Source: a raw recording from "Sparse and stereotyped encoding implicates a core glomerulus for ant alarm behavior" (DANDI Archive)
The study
The authors image odour-evoked calcium signals in the antennal lobe, the first smell centre of the brain, in living clonal raider ants (Ooceraea biroi). They ask how alarm pheromones are represented across glomeruli, and how alike this is between individuals.

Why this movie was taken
It is a negative control, one of many recordings in which an ant receives an alarm pheromone, a general odorant or paraffin oil alone. This worker (92-99 days into adulthood) received paraffin oil from 2.3 to 7.3 s. Olfactory sensory neurons express GCaMP6s, which brightens as calcium rises. Two-photon imaging of the right antennal lobe; up is lateral, right is anterior, though the picture may be rotated or mirrored. Left: fluorescence, dim planes brightened. Right: rise over the first two volumes, black 0% or less to white +150%; falls are not shown, and movement or depth drift can cause speckle, patches or bright edges. Both are maximum projections of 8 of 33 planes, 15 µm apart (35-140 µm deep), so depth is lost. Sideways movement was cancelled; bleaching was not corrected. 40 volumes, about 1.2 s apart, 0 to 47.18 s; 0.385 µm per pixel. Not chosen for its content; may be uneventful.

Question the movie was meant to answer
Does fluorescence in the antennal lobe change during or after paraffin oil alone, and if so where and when?

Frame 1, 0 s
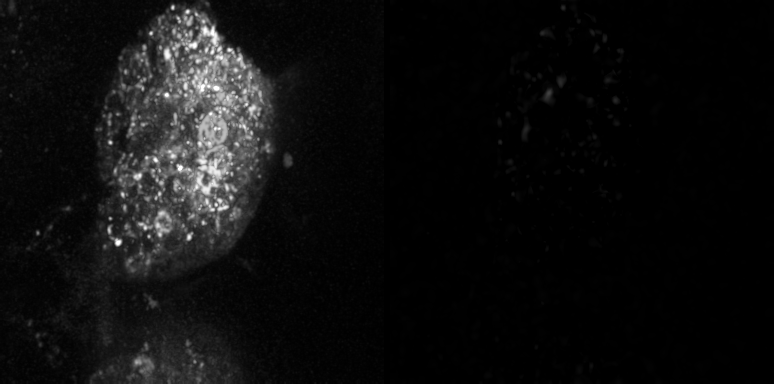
The olfactory sensory neurons are at rest before the stimulus, and their axon endings fill this antennal lobe with baseline GCaMP6s fluorescence. Their cell bodies lie in the antenna. Each neuron sends an axon into the lobe, where, from other work, axons carrying the same odorant receptor converge on a glomerulus, and clonal raider ants have roughly 500 of these. Odour binding opens receptor channels, the neuron fires, and calcium enters its terminals to drive transmitter release onto projection neurons and local interneurons, which are unlabelled here. A response would therefore brighten whole glomeruli, reporting sensory input rather than the lobe's output.

The lobe is a compact oval of dense bright puncta, probably axon varicosities and bundles, though some may be autofluorescent granules. A few rounded profiles, including one with a smooth bright rim and darker patches inside, could be glomeruli, but depth is collapsed. The weaker tissue beyond the medial edge may belong to a neighbouring brain region.

Paraffin oil, the odour solvent, tests whether its delivery or trace volatiles alone excite these neurons. The change map has only sparse small spots, mostly in the lateral half. Because this volume is part of its own baseline, they probably reflect noise or slight tissue movement, not an evoked response.

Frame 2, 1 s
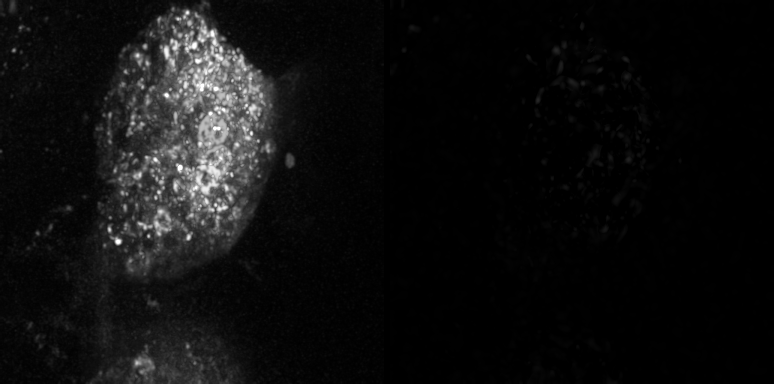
The sensory neurons are still at rest, more than a second before the paraffin oil, and no glomerulus-sized region brightens. The large rounded profile and the ring-shaped ones near the posterior and medial parts of the lobe keep their form and nearly the same fluorescence, so resting calcium in those terminals appears steady.

What differs is fine-grained: individual puncta sharpen, fade or shift slightly, and the faint rises now trace small spots and slivers through the lobe, including its anterior margin, rather than the earlier set. Because the baseline averages just these two volumes, a rise in one must appear as an unseen fall in the other, so this swap is expected. The brain probably moved slightly in depth, perhaps from muscle or gut movement or haemolymph pulsation, carrying varicosities in and out of the sampled planes. Brief spontaneous firing in single axons cannot be excluded. This sets the flicker that any oil response must exceed.

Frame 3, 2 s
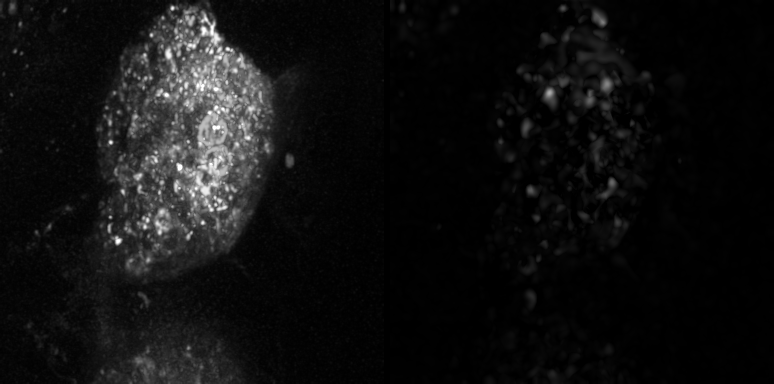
The antennal lobe appears to have moved in depth just as oil delivery begins, and I see no clear sensory response. The large rounded profile, probably a glomerulus, now shows a narrower outline with a thicker rim, and a second ring has come into view on its medial side. Puncta have rearranged across the lobe, and the lateral tip has gained a sharp bright edge. Calcium entering terminals should brighten a glomerulus without changing its outline, so a different slice through the same tissue fits better.

The rises are stronger than before, but this is also the first volume outside the baseline. They form scattered patches and slivers, bands near the lateral end and faint spots medial to the lobe, a spread that suits displacement better than activation of a few receptor types.

Some patches, the brightest in the lateral half, approach the size of a small glomerulus, so local calcium entry is possible. The oil has had little time to reach the antenna, so persistence and a stable outline in later volumes would be the test.

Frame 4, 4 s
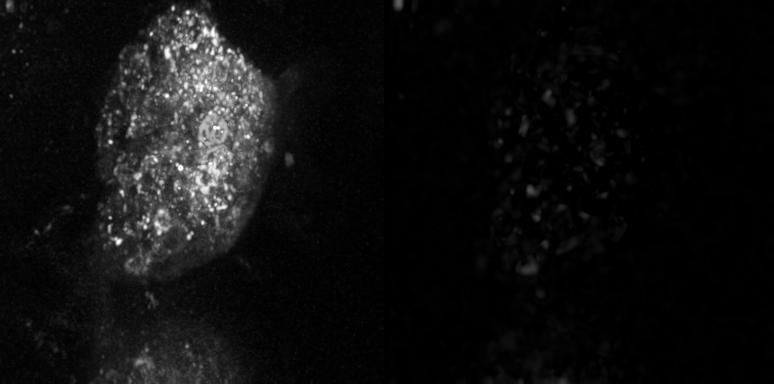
The sensory neurons show no clear response about a second into the oil. The rises of the last volume have mostly weakened while delivery continues, and the bands near the lateral tip have almost gone. The large rounded profile has regained a broader outline and the ring medial to it is less distinct, so the lobe has probably moved partway back in depth.

The persistence test gives a mixed answer. A few patches remain in place, notably one in the posterior-medial part of the lobe at similar strength, and two in the lateral half that are dimmer, one also narrower. Slow GCaMP6s decay or weak local calcium entry could explain these, but so could tissue still displaced from its baseline position. A new patch at the lobe's medial end and a partial ring near the rounded profiles look more like shifted edges than a filled glomerulus. No coordinated activation accompanies the oil so far.

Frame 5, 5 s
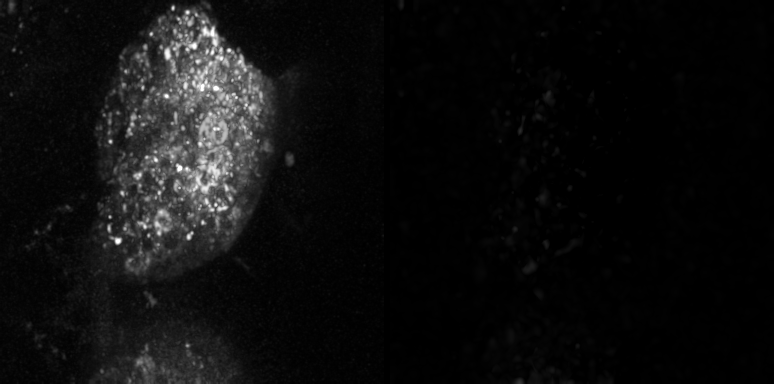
The sensory neurons show no response two and a half seconds into the oil, and the scattered rises have nearly vanished. The patch in the posterior-medial lobe, which looked persistent in the last volume, is gone. One lateral patch, the one at the medial end and a thin sliver remain, all fainter. The large rounded profile keeps its outline, while a small ring in the medial lobe looks more complete, so the tissue has probably settled back close to its baseline depth.

A fade across so many places at once fits one shared cause, the brain returning to position, better than separate receptor channels closing. The lobe as a whole has also dimmed by 6-7%, probably through GCaMP6s bleaching, although a fall in terminal calcium would look the same and the change map hides it.

This is not yet a fair test of the oil. In two pheromone recordings from the same ant, the clearest glomerulus-sized rises begin only at about 8 s, so vapour may not have reached these neurons.

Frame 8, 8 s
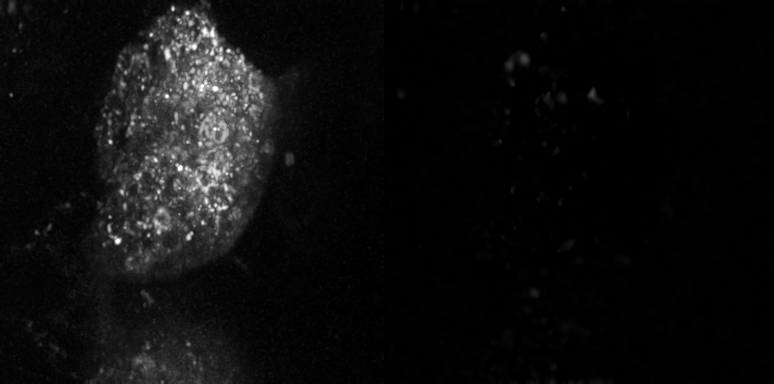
Most of the sensory neurons still show no common response as the oil ends at 7.3 s, but one small site now looks like a possible calcium rise. In the posterior-lateral part of the lobe, a cluster barely visible at 6 s strengthens at 7 s and reaches about 25% at 8 s, forming a partial ring roughly 7 by 9 µm, about the size of a small glomerulus. The puncta in it brighten by about 40% in raw fluorescence while their surroundings stay level and the lobe as a whole has dimmed to about 86% of its start.

The timing suits an evoked rise: in two pheromone recordings from this ant, the clearest patches also begin at about 8 s. A ring is no argument against calcium either, because honeybee sensory axons branch mainly in the outer region of each glomerulus (PMC4148592). However, puncta at the site are also rearranging, so a local depth shift or spontaneous firing could produce the same rise.

Other sites only flicker: a lateral patch peaks at 6 s, a spot just medial to the lobe at 7 s, and an anterior-lateral patch appears at 8 s without brighter raw fluorescence. The patch at the lobe's medial end is gone.

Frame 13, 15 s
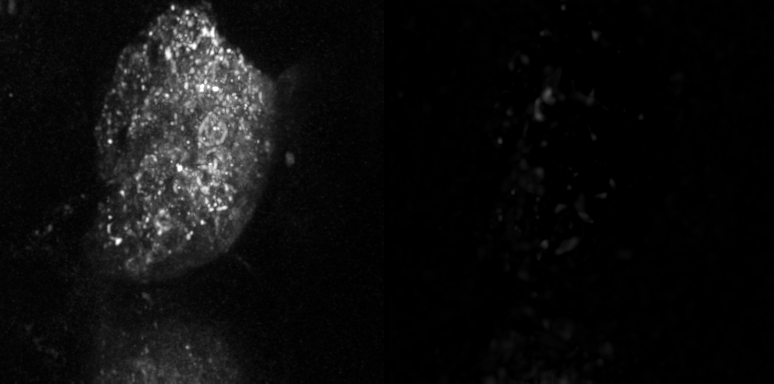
The sensory neurons show no coordinated response to the oil or its end, while the posterior-lateral partial ring fades as a small calcium rise might. It holds its strength at 10 s, falls to about half by 11-12 s and to faint spots by 15 s. A decline over several seconds fits calcium clearing from a few terminals, and resembles the course of a rise evoked by the alarm pheromone 4-methyl-3-hexanol in the same ant, but puncta around it also shift, so a structure leaving the sampled planes remains possible.

Elsewhere, movement is the likelier cause. At 10 s, a brief streaked rise straddles the anterior-lateral margin and is gone a volume later, which fits a quick movement. Scattered rises increase at 12 s, weaken at 13 s and partly return at 15 s, including a curved patch in the lateral half and a sliver near the medial end. Speckle in the tissue beyond the medial edge also grows, while the small medial ring blurs and the large rounded profile's rim thins. Such broad changes suit slow depth drift better than a delayed odour response, though weak spontaneous firing could hide within them.

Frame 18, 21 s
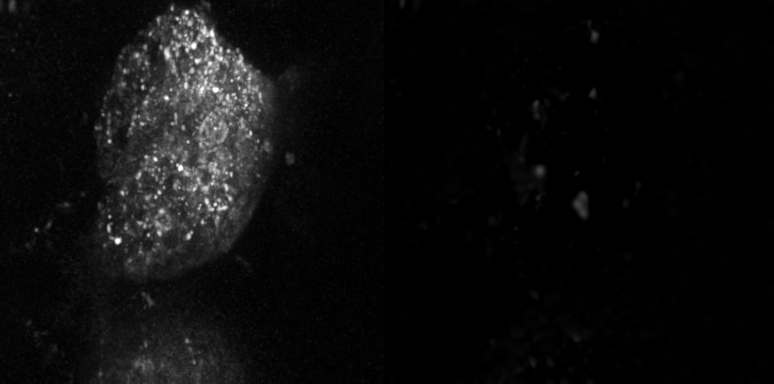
The sensory neurons still show no widespread response, but one small site may hold a local calcium rise. In the medial half of the lobe, medial to the large rounded profile, slivers present at 15 s give way to a filled patch at 16 s, which holds its place at about 22-31% through 21 s. It measures roughly 10 by 6 µm, like a small glomerulus, and is about as strong as the patch evoked by the alarm pheromone 4-methyl-3-heptanol in the same ant.

This begins more than 8 s after the oil ended, too late to be an obvious response to it. Spontaneous firing in axons that share a glomerulus is possible, though a plateau this long would need continued firing. The puncta around it hardly rearrange as it fills, which makes a sudden displacement less easy to invoke. Yet the raw image there does not brighten; a rise in a dim plane could be hidden behind a brighter one, so a shift in depth is not excluded.

A fainter spot in the posterior half also strengthens. Meanwhile the curved lateral patch, the medial sliver and the speckle beyond the lobe have mostly faded. The lobe has now dimmed by about a fifth, probably from bleaching, which would push weak rises below detection.

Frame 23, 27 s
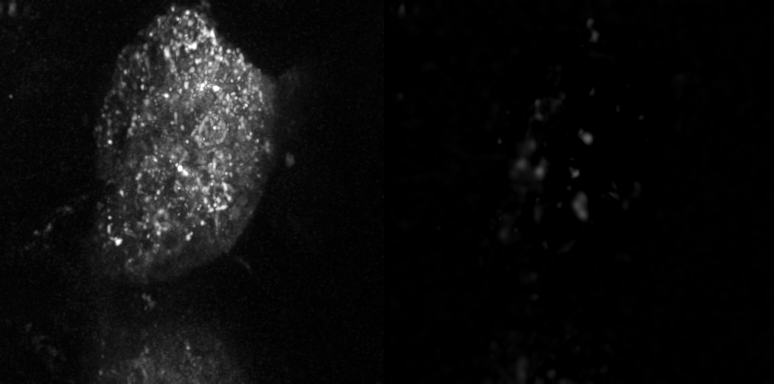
The sensory neurons still show no coordinated late response to the oil, and most of the new rises mark another depth shift. Puncta rearrange across the lobe between 21 and 24 s. The large rounded profile gains a second outline along its posterior side, the ring of puncta medial to it sharpens, and an arc of puncta emerges lateral to it. A small rise at 27 s lies about where that outline appeared, so it is probably displaced tissue.

At 22 s, in the first volume of this shift, a bright spot appears beside an already bright punctum near the lobe's centre and stays. One varicosity loading with calcium could do this, but the timing makes a structure drifting into view more likely.

The filled patch medial to the profile holds its place and much the same strength through the shift, now for about 11 s. That steadiness weakens the case for simple displacement and leaves sustained spontaneous input a fair alternative, though its layer may have moved less. The posterior spot gains a diffuse halo by 25-27 s, where raw fluorescence recovers from about 61% to 84% of its start. This coincides with the shift, so it need not mean calcium entry.

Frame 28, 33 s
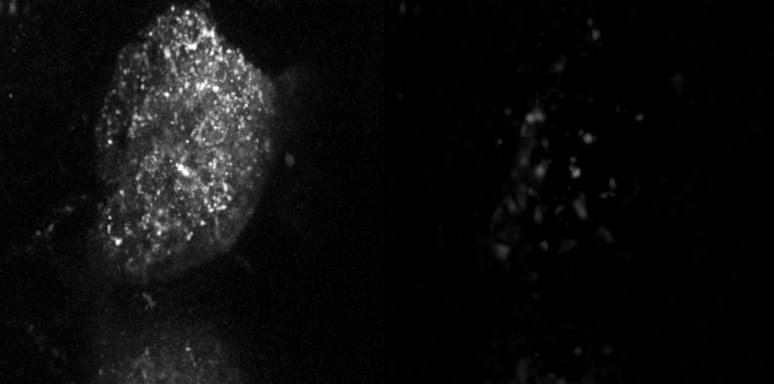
The sensory neurons still show no odour-like response, but rises now spread along the posterior side of the lobe more than 20 s after the oil ended. The diffuse halo seen at 27 s stretches into a lateral-to-medial band by 29-30 s, then patches join it further medially, reaching the posterior-medial corner by 33 s.

Raw fluorescence rises too, to about one and a half times its starting level at the band's lateral end and in the posterior-medial corner, although the lobe as a whole remains about a fifth dimmer. Spontaneous calcium entry into several glomeruli could look like this. But such a gradual, continuous spread along one flank fits a slow tilt or depth drift better, and the puncta on that side now match their starting pattern poorly. The small medial ring also loses definition by 33 s.

The filled patch medial to the large rounded profile dims and narrows while the posterior rises grow, but it is still visible. Calcium clearance could do that, though so could the same drift moving it out of the sampled planes. The bright spot near the lobe's centre persists, still punctum-sized.

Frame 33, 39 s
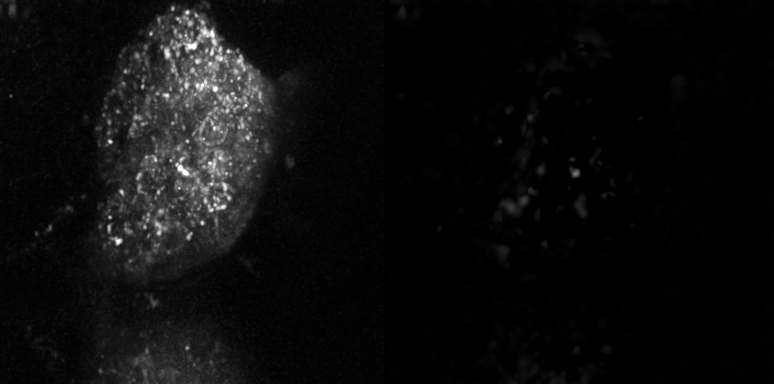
The rises in the sensory terminals subside more than 30 s after the oil ended, again with no coordinated response, while the lobe as a whole stays about 22% dimmer than at the start. The band along the posterior side holds until about 36 s, although its lateral end starts fading at 34 s, then weakens over most of its length by 38-39 s, leaving mainly a patch in the posterior-medial lobe. The spot beside the large rounded profile and the patches near the medial end fade with it.

The decline is smooth over several seconds, so slow calcium clearance from terminals is possible. A further change of tilt would look much the same, and the ring medial to the profile sharpens again by 39 s. However, the posterior puncta have not yet regained their starting pattern, so the lobe has not simply moved back.

The filled patch medial to the profile is still there, about half as strong as at 27 s. The central punctum's rise also persists. A faint streaked rise near the lateral tip, from about 34-35 s, suggests that tissue there is still displaced.

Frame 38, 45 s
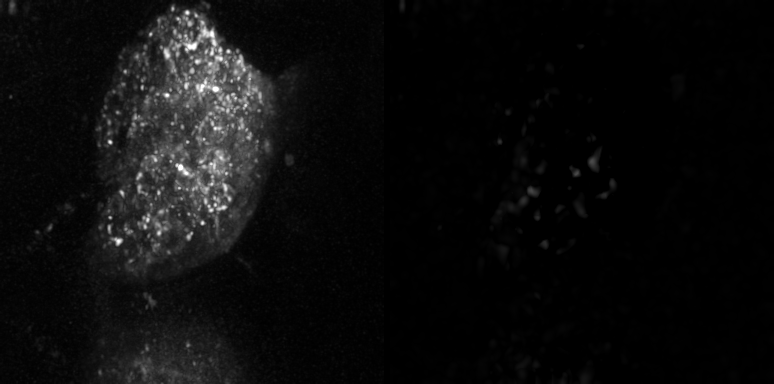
The sensory neurons still show no coordinated response almost 38 s after the oil ended, but a new local rise appears in the anterior half of the lobe. Just medial to the large rounded profile, slivers first seen at 39 s thicken into a patch at 42 s, which peaks at 44 s and is slightly weaker at 45 s, with a smaller curved one beside the puncta ring further medially. Spontaneous firing in axons sharing a glomerulus could do this. However, the profile's rim fades over the same seconds while a rounded group of puncta becomes clearer where the patch lies, and raw fluorescence there stays well below its starting level, so one layer of the lobe is probably replacing another in the sampled planes.

The streak near the lateral tip weakens at 40 s, returns from 41 to 44 s and is gone at 45 s, too erratic for slow calcium clearance and more like brain movement. The posterior band continues to weaken, with a brief partial return. The central punctum and the older filled patch persist, both dimmer.

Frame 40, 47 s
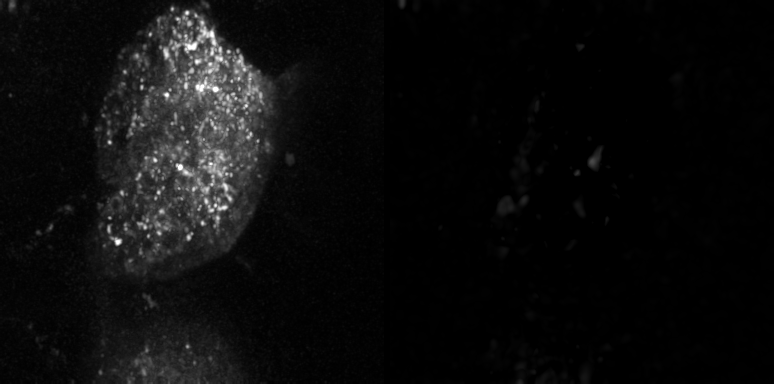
The sensory neurons end the recording with no coordinated response to paraffin oil, almost 40 s after it stopped. The lobe is about 22% dimmer than at the start, probably from bleaching with some depth drift, although a slow fall in resting calcium cannot be separated from these.

Many scattered rises drop together within one volume at 46 s, including the curved patch beside the puncta ring, just as the puncta in the posterior and medial parts come to match their starting pattern better. A pheromone-evoked rise in this ant took about 6 s to halve, so a common drop this fast fits brain movement better than calcium clearing.

The anterior patch medial to the large rounded profile holds to the end, so displaced tissue or continuing spontaneous input could explain it. At 47 s a filled patch in the posterior-medial lobe, left over from the earlier posterior band, partly recovers without regaining its strength of 33-38 s. A small ring of puncta looks clearer there while a larger ring farther anterior loses its posterior rim, suggesting another depth shift.

Across the recording, rises during the oil were mostly scattered and brief, the posterior-lateral ring being the best-timed exception, and later ones often accompanied tissue shifts. Weak local activity, or calcium falls hidden from the map, cannot be excluded.

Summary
Olfactory sensory neurons carry odour information from the antenna to the antennal lobe, where, from other work, axons sharing a receptor converge on a glomerulus. GCaMP6s in their terminals would brighten such a unit when receptor-driven firing admits calcium.

Here the terminals gave no coordinated rise. The lobe as a whole dimmed by about 15% by 10 s and 22% by the end, probably from bleaching with some depth drift, as it also did in pheromone recordings from this ant. Scattered rises appeared at 2 s, as oil delivery began, with a strong rearrangement of lateral puncta, and had largely faded by 5 s. A posterior-lateral partial ring grew at 6-8 s, reached about 25%, and faded by 15 s. A small medial patch filled in at 16 s, held at about 22-31% to 29 s and then slowly dimmed. A band along the posterior side spread from about 27 to 33 s and weakened by 39 s. An anterior patch formed from 39-42 s, and a remnant of the posterior band partly recovered at 47 s.

Many of these rises came with rearranged puncta, and the large rounded profile, clear at 0 s, was hardly recognisable by 47 s. Slow movement in depth therefore probably explains most of them. The ring and the medial patch are harder to dismiss.

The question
I saw no coordinated, widespread rise during or after paraffin oil. Fluorescence did change locally. The earliest rises were small and brief (2-5 s); scattered rises at this time also appear in two other ants' controls and in pheromone recordings, so they are not specific to the oil or this trial. The posterior-lateral ring is the only well-timed candidate: it peaked at 8-10 s, when pheromone patches also begin or peak in this ant, and its raw puncta brightened by 40-50% while their surroundings did not. Puncta there also moved, so one trial cannot settle whether it was evoked, spontaneous or displaced. Larger changes came late: the medial patch from 16 s and the posterior band (33 s frame), too late for an obvious oil response.

The movie answers partly. It argues against strong, widespread excitation, but movement, progressive dimming, the two-volume baseline and hidden falls leave weak responses or inhibition undecided. Repeated oil and air-only trials would show whether the ring returns.

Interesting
1. The large rounded profile has a smooth rim and a darker, patchy interior at 0 s, and the rise at 8 s was also ring-like. In honeybees, sensory axons branch mainly in the outer regions of glomeruli (PMC4148592), so ants may arrange terminals likewise, leaving the core to other neurons. I am moderately unsure, since either could be another structure. Single-plane stacks with synaptic and projection-neuron labels would test this.

2. The patch from 16 s was about as strong as one evoked by the alarm pheromone 4-methyl-3-heptanol in the same ant. It filled while nearby puncta were nearly still and stayed through the shift at 21-24 s, which hints at spontaneous receptor-specific firing. Developing sensory neurons of this ant show spontaneous calcium events (PMC13733831), but adults may differ. Confidence is low, because its raw fluorescence did not brighten in the projection. Single-plane data, a calcium-insensitive red marker and longer oil-free recordings would separate these.

3. Some puncta, including one near the lobe's centre, stay bright throughout. They could be varicosities with high resting calcium or autofluorescent granules, perhaps age-related in this old worker. I cannot tell which. Spectral imaging of young and old ants, with and without GCaMP6s, would help.

